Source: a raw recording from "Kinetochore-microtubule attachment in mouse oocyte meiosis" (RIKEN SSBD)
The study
The authors ask how the stability of kinetochore-microtubule attachments is regulated in time and space during meiosis I in mouse oocytes, looking at Aurora B/C kinase, the phosphatase PP2A-B56, BubR1 and Cdk1.

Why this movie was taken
It is one of many recordings of oocytes expressing mNeonGreen-Nsl1, PP2A-B56ε-mNeonGreen or PP2A-B56ε-mNeonGreen-Nsl1, collected to compare these conditions. Which one this oocyte had is not recorded; the file name lists only the two Nsl1 fusions, but does not settle it. Left panel: confocal fluorescence, a maximum projection of 17 planes 1.5 µm apart; green is the fusion, magenta is H2B-mCherry (chromosomes). Right panel: transmitted light, middle plane only. 60 frames, about 15.1 min apart, from 0 to 891.4 min; the stage at the first frame is not recorded. Field 30 µm, so the whole oocyte may not be in view. Jumps of the whole field are probably the microscope re-centring. Images are smoothed, gamma 0.8, with one fixed contrast per channel, so a weak channel can be mostly background; bleaching is uncorrected. Depth is lost in the projection, and events shorter than 15 min can be missed. It was not chosen for what it shows.

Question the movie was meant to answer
How do the chromosomes and the green fusion behave over time in an oocyte expressing one of these fusions, and does the phosphatase fusion make a difference?

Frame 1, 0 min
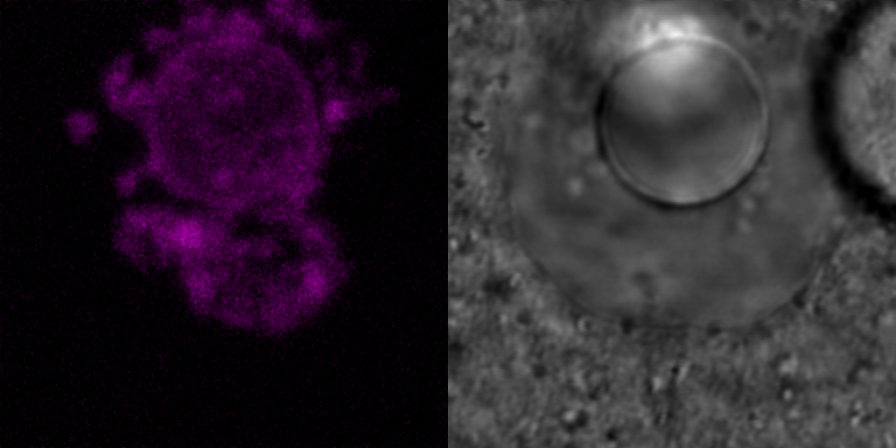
This mouse oocyte is still arrested in prophase I, its nucleus (the germinal vesicle) intact. In transmitted light a smooth boundary separates clear nucleoplasm, roughly 20 µm across, from granular cytoplasm, and encloses one large round nucleolus. H2B-mCherry marks chromatin as a shell over the nucleolus, with clumps around it and a larger mass beside it. This resembles the surrounded-nucleolus state, which in other work marks fully grown oocytes competent to resume meiosis. The chromosomes are not yet individually condensed bivalents. The curved dark-edged body beside the nucleus is possibly an oil droplet left by microinjection.

Normally, rising Cdk1 activity breaks down the nuclear envelope, the chromosomes condense, and a spindle without centrosomes assembles around them. Nsl1, part of the Mis12 complex, helps kinetochores hold microtubules. Aurora B/C phosphorylation weakens those attachments; PP2A-B56, recruited through BubR1, opposes it. Attachments stabilise gradually before homologues separate and a polar body is extruded.

Fusing B56ε to Nsl1 should hold phosphatase at kinetochores, perhaps stabilising attachments too early. No fusion signal is visible at this contrast: it may be too weak, dilute, or not yet concentrated at kinetochores. So this frame cannot reveal which construct is present, and with no spindle, attachment is not yet being tested.

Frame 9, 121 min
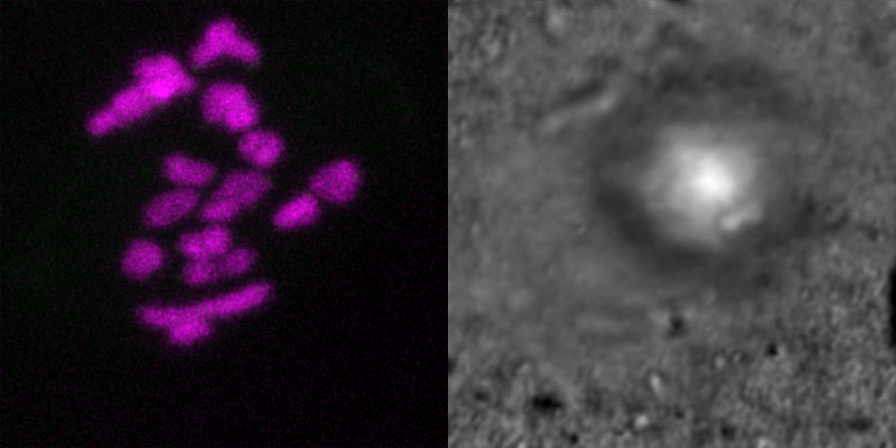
The oocyte has resumed meiosis and moved into prometaphase I. By 15 min the nuclear boundary and nucleolus were gone and the chromatin had collapsed into a compact mass, so germinal vesicle breakdown fell in the first interval, as expected when Cdk1 activates. Condensation followed: H2B-mCherry brightened as chromatin packed into thick bodies, mostly resolvable as bivalents by 60 to 76 min, though some still overlap.

The chromosomes then spread from a clump about 16 µm across to a scatter about 22 µm long, partly ring-like at 106 min. Microtubules are unlabelled, but a growing acentrosomal microtubule ball probably pushes chromosomes to its surface; the granule-poor zone around them fits organelle exclusion. The long rods at 121 min may be bivalents under tension or overlapping neighbours.

No metaphase plate exists yet. Very faint fusion foci begin to show on several bivalents between about 91 and 121 min, as expected if newly translated protein is loading onto kinetochores, but they are too weak to judge premature stabilisation. The bright glow outlives the nucleolus, so it is probably an out-of-focus droplet.

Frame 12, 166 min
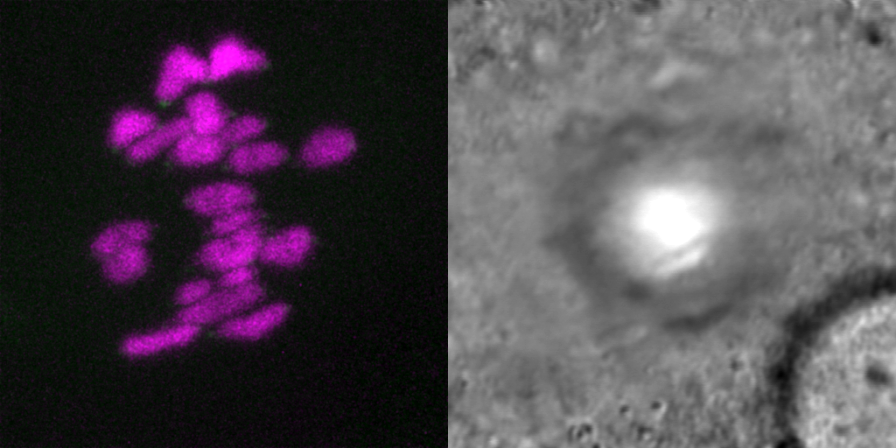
The oocyte is still in prometaphase I, but its bivalents are beginning to organise around a common spindle axis. They reshuffle at 136 and 151 min, leaving gaps through the middle of the scatter. By 166 min many lie in a central column, with outliers on both sides. Many have their long axes roughly across this column, as expected if microtubules pull homologous kinetochores toward opposite poles. The acentrosomal microtubule ball is probably becoming bipolar, with congression under way; chance overlap in the projection could exaggerate the column. It is still over 20 µm long, so this is not a compact metaphase plate.

Fusion foci, only just detectable at 121 min, now sit at the ends of many bivalents, where mouse kinetochores lie. The cytoplasmic haze rises with them in this frame, so their extra brightness at 166 min is not evidence of sudden recruitment; slow accumulation of translated protein is likelier. Nsl1 fusions would go there, but B56 can also be recruited there, so the construct remains unresolved.

The lower rod at 121 min later resolves into separate bodies, favouring overlap over stretching there.

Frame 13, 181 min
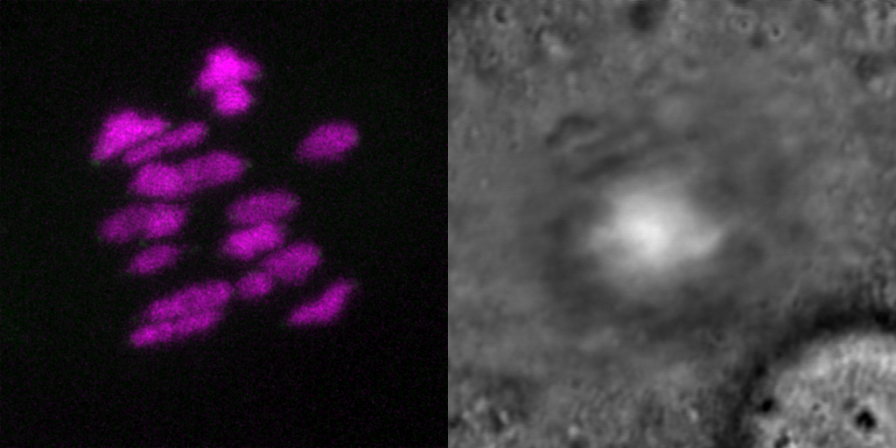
The bivalents now share an orientation more than a position. Most lie with their long axes nearly parallel, while the central column seen at 166 min has opened into two loose groups with a gap between them. That column was therefore a transient arrangement or partly chance overlap, and it was weaker evidence of congression than I suggested. The scatter is still about 21 µm long and 18 µm across, with outliers and a compact pair at one end that does not fit the common direction.

Parallel bivalents are what a bipolarising spindle would produce, with its microtubules pulling homologous kinetochores along one axis. The positional reshuffling suggests forces are still unbalanced and attachments probably turning over, as known in prometaphase I oocytes when Aurora B/C activity is high. Microtubules are unlabelled, so attachment itself is not shown.

Weak fusion foci sit at one or both tips of many bivalents, on the ends that face along the shared axis. They are a kinetochore pattern, since equally sharp spots are rare elsewhere in the cytoplasm, and they support homologous kinetochores facing opposite ways. They do not tell which construct is present.

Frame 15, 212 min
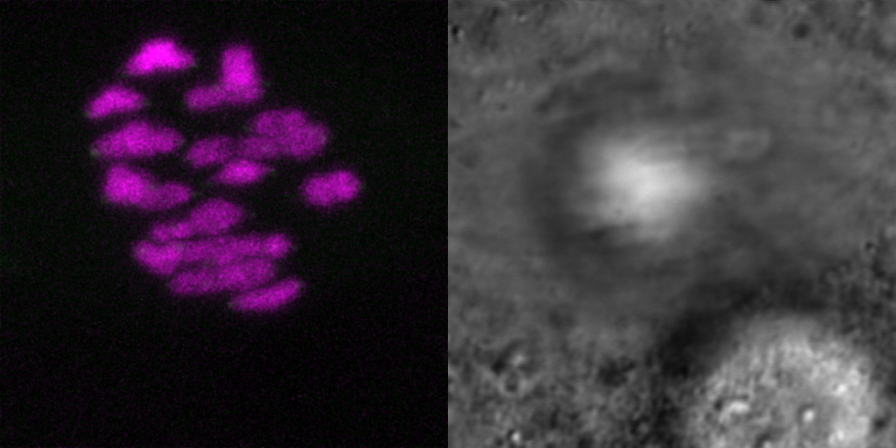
The bivalents remain in prometaphase I, and their shared axis is becoming more regular while their positions keep changing. The two loose groups mix at 196 min, and by 212 min several bivalents form a closely stacked, nearly parallel set at one end. The scatter is only slightly tighter, about 20 by 15 µm instead of 21 by 18 µm at 181 min, and an outlier remains, so there is no metaphase plate. The compact pair from 181 min separates, and one member still lies across the common direction.

The bivalents' common tilt also flattens, which would fit a bipolarising spindle turning as a unit, although whole-oocyte rotation could do the same. Probably opposing microtubule pulls orient most bivalents before forces balance well enough to align them.

The transmitted-light glow stays centred among the chromosomes while the dark-edged droplet shifts independently, so it may come from the organelle-poor spindle region rather than an out-of-focus droplet, as I had suggested.

Weak fusion foci persist at the tips of most bivalents, with opposite ends of the same bivalent often both marked. Kinetochores therefore carry the fusion, but neither its identity nor any phosphatase effect can be read from this.

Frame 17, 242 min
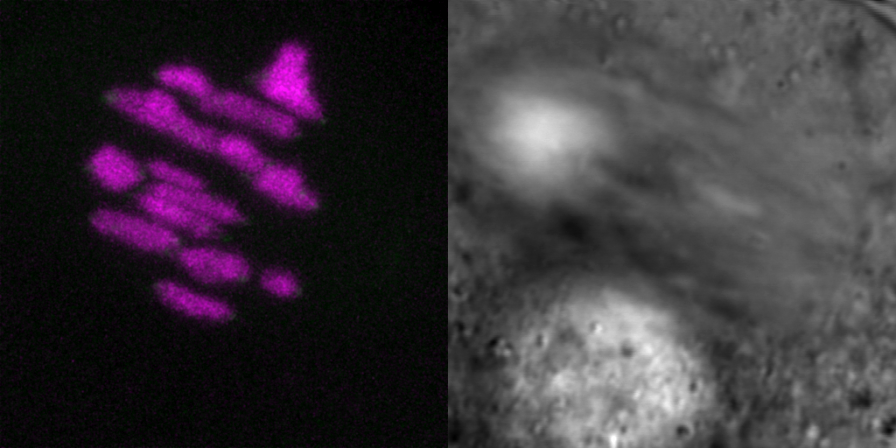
The spindle now appears bipolar, with nearly all bivalents sharing its axis but not yet its equator. From 212 to 242 min their long axes turn together by roughly 30°, and faint transmitted-light streaks now run parallel to them, probably microtubule bundles or the organelle-poor spindle matrix. This strengthens the case that the whole spindle is turning, though whole-oocyte rotation remains possible. The oocyte's edge also enters the field, about 18 µm from the centre of the chromosomes, so the spindle may be starting to move toward the cortex.

Many bivalents look slender with tapered ends, as expected when homologous kinetochores are pulled toward opposite poles. Yet several lie nearly end to end along the axis rather than side by side, so alignment still lags orientation and this remains prometaphase I. A bright pair at one side overlaps and does not fully fit the common direction.

The glow now sits beside the chromosomes, contradicting my suggestion that it comes from the spindle region; an out-of-focus droplet is again likelier.

Fusion foci mark most of the tapered tips, so the ends being pulled are kinetochore ends, but the foci cannot show phosphatase effects.

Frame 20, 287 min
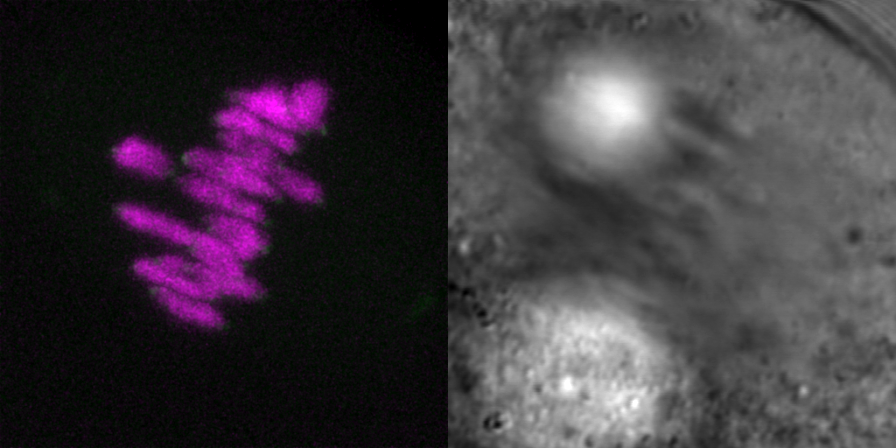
The bivalents are now congressing: having shared the spindle axis at 242 min, most now share its equator too. Narrowing along that axis comes first, by 257 min, as bodies that lay end to end move side by side. Close stacking follows mainly between 272 and 287 min, when the scatter shortens from about 21 to 19 µm. The result is a rough, slanted band with bivalents roughly across it, a late-prometaphase arrangement, though projection exaggerates the crowding.

Probably opposing kinetochore pulls and pushing on chromosome arms are approaching balance. Congression is incomplete: one bivalent sits several micrometres toward one pole and a slender one below it extends the same way, possibly through unequal attachment. Streaks in transmitted light still parallel the bivalents, supporting a persistent bipolar spindle. Between 242 and 257 min the chromosomes' centre moves a few micrometres nearer the cell edge, to about 15 µm, and then stays there.

Fusion foci sit at bivalent tips on both poleward sides, a clear kinetochore pattern, and a weaker fusion signal over the chromosome bodies is also rising. The construct is still not identified, and this alignment cannot be credited to phosphatase.

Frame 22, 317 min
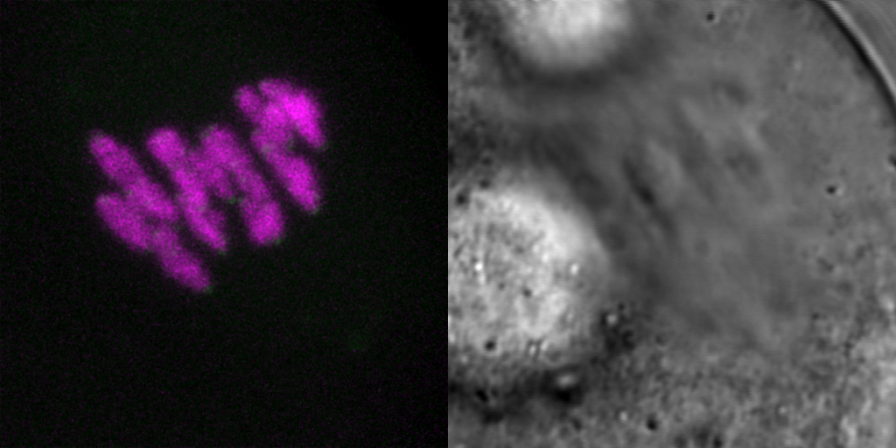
The bivalents keep a bipolar axis but have not settled at one equator. By 302 min the close stack had loosened, with gaps opening, so some of the congression I described at 287 min was transient or crowding in the projection. By 317 min bivalents form a broader slanted band about 16 µm long. Several still lie staggered end to end, so this remains late prometaphase. The outlier toward one pole is still separate at 302 min, then can no longer be told apart; it has probably joined the band or overlaps it.

The common axis turns another 30° or so, and the transmitted-light streaks turn with it. The large droplet beside the spindle swings the same way, favouring rotation of the oocyte or its cytoplasm over a spindle turning alone.

Fusion foci remain at bivalent tips on both sides and brighten a little, together with the signal over the chromosome bodies. Much weaker patches lie about 12 to 15 µm from the chromosomes beyond both ends of the axis and turn with it, clearest at 302 min. Matched ends favour pole-associated signal over a single autofluorescent aggregate, but neither pattern identifies the construct.

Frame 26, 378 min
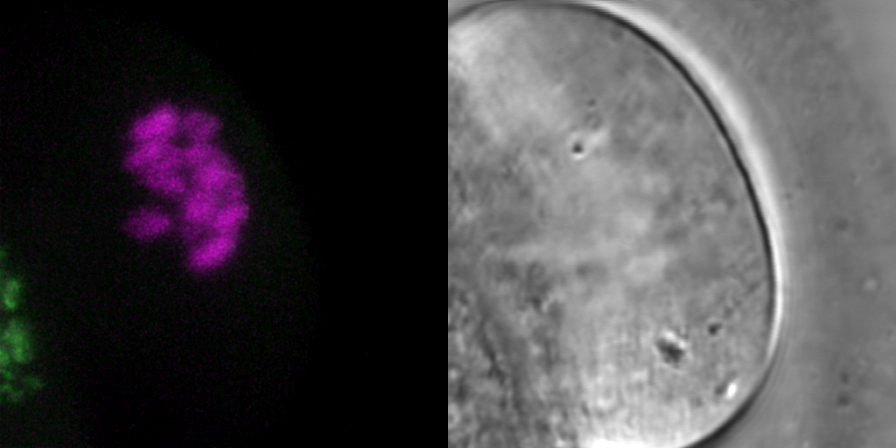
The oocyte has entered anaphase I: its homologous chromosomes come apart between 347 and 363 min. Beforehand, the bivalents stay stretched and parallel, staggered rather than in a compact plate, and their axis swings back by nearly 30°. By 363 min about thirty or more shorter bodies replace them, scattered over about 25 µm, many carrying fusion foci. That fits APC/C activating separase, which cuts arm cohesin so homologues can part, though neither is labelled. The separation is uneven, with bodies scattered between two loose groups.

By 378 min the field has jumped, and one compact chromosome mass, about 11 µm long with a body trailing it, lies near the cortex. It is probably one segregated set, with its partner out of view; polar body extrusion is not shown. The bright fusion-channel clumps lie behind this set, away from the cortex, where the spindle midzone would be. In another oocyte recorded the same day, a fusion-positive bar formed between the separating sets, so midzone is likelier than a stray aggregate.

Other mouse oocytes enter anaphase 7 to 9 hours after nuclear breakdown [PMC6168559], so under six hours is early. Prematurely stable attachments could do this, but that same-day oocyte took as little time, so strain or handling may explain it.

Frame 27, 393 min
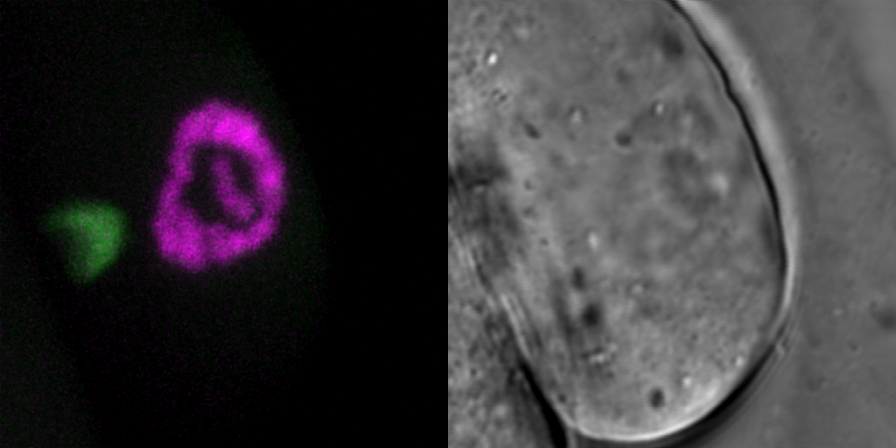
The oocyte has moved into telophase I and is apparently dividing. The chromosome set that was a loose mass at 378 min has closed into a brighter, continuous ring about 8 by 12 µm, with a faint strand inside and no separate bodies. In other work, segregated sets often form such a ring around the spindle pole, and this one is probably seen obliquely. Clustering or recompaction could make it brighter; a hollow left by a re-forming nucleus is less likely so early.

A deep cleft with folded edges now bounds this lobe, as expected of a cytokinetic furrow driven by an actomyosin ring. The lobe is over 20 µm across, so it is either a large polar body or the egg itself; the cropped field cannot say which.

The scattered fusion-channel clumps have become one smooth wedge between the ring and the cleft. This is what a midzone would do as the furrow squeezes it toward a midbody, and it fits the position of the clumps at 378 min. Midbodies of mouse oocytes also concentrate newly made protein [PMC10654508], so midbody enrichment need not mean B56. Weaker fusion signal follows the chromosome ring itself. The construct remains unresolved.

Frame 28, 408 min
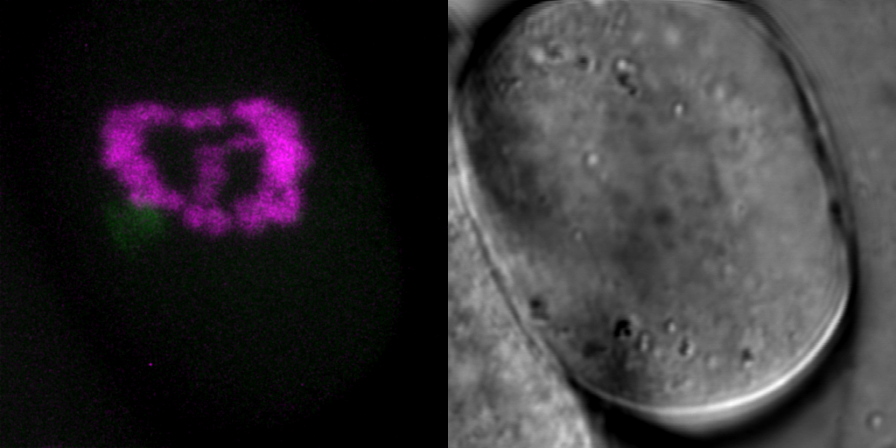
Cytokinesis now looks nearly or fully complete. At mid-plane this lobe is enclosed by its own membrane almost all the way round, and a continuous boundary separates it from the coarsely granular cell beside it. The closed outline, roughly 25 µm across, makes a large first polar body the likelier reading, with the neighbour probably the egg. A thin cytoplasmic bridge in another plane remains possible.

The chromosome ring widens to about 14 by 9 µm and breaks into chunky segments, with a strand across its middle. The spindle microtubules holding the set together are probably reorganising, though a turned view could also widen it. The chromatin stays condensed, which argues further against a re-forming nucleus.

The fusion-channel wedge dims to a diffuse patch against the ring. A midzone remnant narrowing into a midbody should stay bright, so the dimming and blur more likely mean that it has moved toward the edge of the imaged depth than that it has dissolved. Weak fusion signal also runs along the chromosome ring, but separate kinetochore foci cannot be told apart there, so the construct remains unresolved.

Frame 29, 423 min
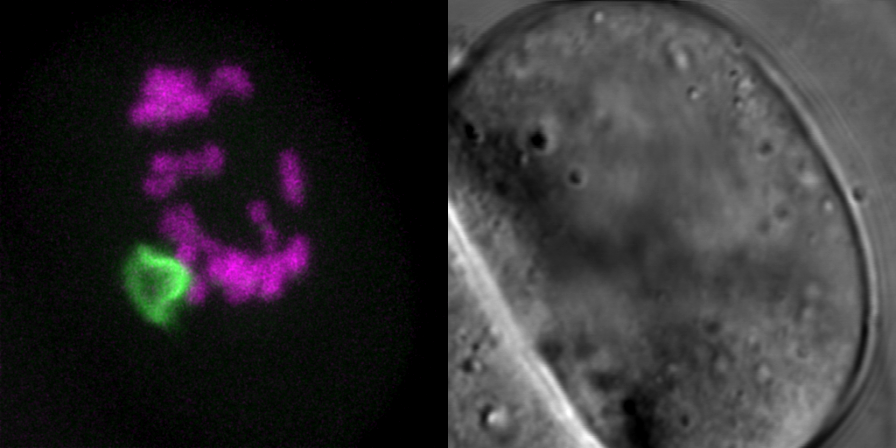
The segregated chromosome set is coming apart rather than settling into a nucleus. The ring of 408 min has opened into an upper cluster, a short chain, an isolated rod and a lower arc, spread over about 18 by 12 µm. Turning could change the ring's outline, but new gaps of several micrometres mean chromosomes have really moved apart. The chromatin stays condensed, as expected between meiotic divisions. Probably the anaphase microtubules have let go, or new ones are pushing the chromosomes about, as in early prometaphase II.

The straight boundary with the neighbouring cell persists, supporting completed cytokinesis. This cell now spans about 26 µm across and at least 30 µm lengthwise, large for a polar body but far below the 70 to 80 µm of a mouse egg, so an oversized first polar body remains the better reading.

The fusion-channel patch returns as a bright, hollow shell about 5 µm wide, touching the chromosomes in projection. Its dimming therefore reflected depth, not loss. A shell suits a midbody, which is built as a ring and in mouse oocytes also carries a cap toward the polar body [PMC10654508], although a vesicle cannot be excluded. Faint fusion foci mark several chromosomes.

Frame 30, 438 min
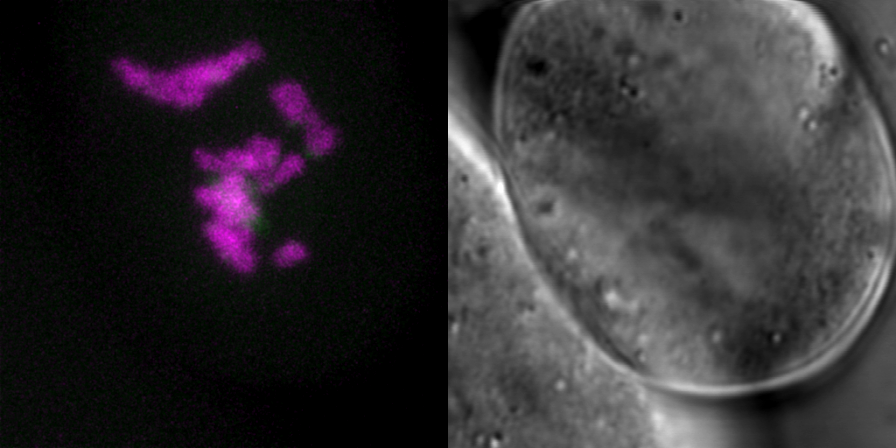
The divided cell is rounding up, while its chromosomes stay condensed and keep rearranging. Its flat contact with the neighbour has become a curved, complete boundary with gaps opening beside it, as expected when the two cells separate after cytokinesis. Its sides turn inward at both ends, giving a body about 26 µm wide and probably little longer. This supports the oversized first polar body reading. Anaphase before the spindle had fully reached the cortex could produce one; the chromosomes' centre lay about 15 µm from the cell edge until anaphase, but without labelled poles this does not settle how far the spindle had migrated.

The chromosomes now form a curved bar about 10 µm long, a tighter lower cluster and a few separate rods, spread over about 18 µm. Residual microtubules may be moving them, although turning of the cell contributes. There is no sign of a nucleus.

The fusion-channel shell is reduced to faint haze over the lower cluster, probably by moving out of depth as before. Small fusion foci are now visible on most of the other chromosomes, so their centromeres keep the fusion after division. That fits a kinetochore protein or a centromere-bound phosphatase, and the construct remains unresolved.

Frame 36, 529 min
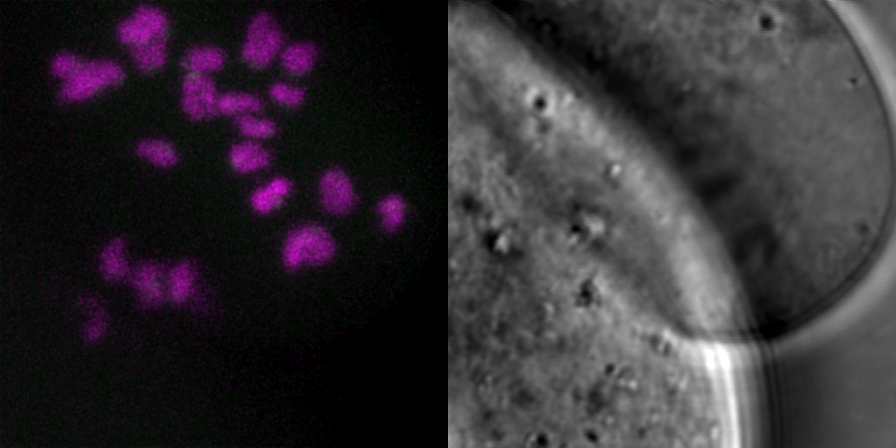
The chromosomes are dispersing as separate condensed bodies, without forming either a nucleus or a metaphase II plate. The clusters shift until 483 min, then loosen quickly: by 499 to 514 min most resolve as short rods, roughly the 20 dyads (paired sister chromatids) expected of one set, scattered over about 22 µm. Their continued condensation probably reflects renewed Cdk1 activity, with microtubules too disorganised to align them, which fits a polar body. A dimmer group beneath the neighbour at 514 and 529 min could be deep-lying members of this set or part of the egg's set.

The two cells press broadly together again, so the separation I described at 438 min did not last.

The fusion shell reappears at 453 min, leaves the chromosomes by 468 min and then stays near the cell-cell contact, with fine threads at its ends by 483 to 499 min. A hollow body with threads at the contact is probably the midbody between polar body and egg; a vesicle or aggregate would not be expected to take that place. It fades by 514 min and is gone by 529 min, probably out of depth. Most dyads carry fusion foci, often at one end, where mouse centromeres lie. That is kinetochore or centromere signal, but the construct remains unresolved.

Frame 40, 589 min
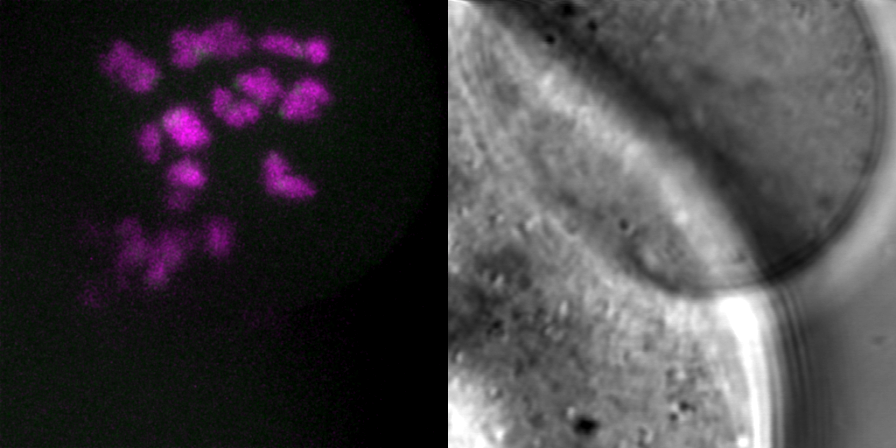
The two divided cells probably each hold a condensed chromosome set, and neither set has formed a nucleus or a metaphase II plate. The dim group shows few bodies at 529 min but about 15 at 574 min, packed into some 11 by 7 µm, while a similar number remains in the brighter scatter. Together they exceed the 20 dyads of one set. This favours the dim group being the egg's own set, over deep-lying members of the polar body's set, although separated sister chromatids could also raise the count. It lies toward the granular cell and fades again by 589 min, probably by sinking out of the imaged depth.

The polar body's dyads keep reshuffling and draw into about 16 by 13 µm by 589 min. Some are V-shaped, as expected of mouse dyads whose arms have parted while protected centromeric cohesin holds the sisters; in other work, shugoshin-bound PP2A-B56 provides that protection [PMC8629431].

Fusion foci sit on most dyads, typically near one end or at the joined end of a V, as expected of mouse centromeres; the dim group carries them too. B56 at shugoshin or Nsl1 at kinetochores would look alike here, so the construct is not identified.

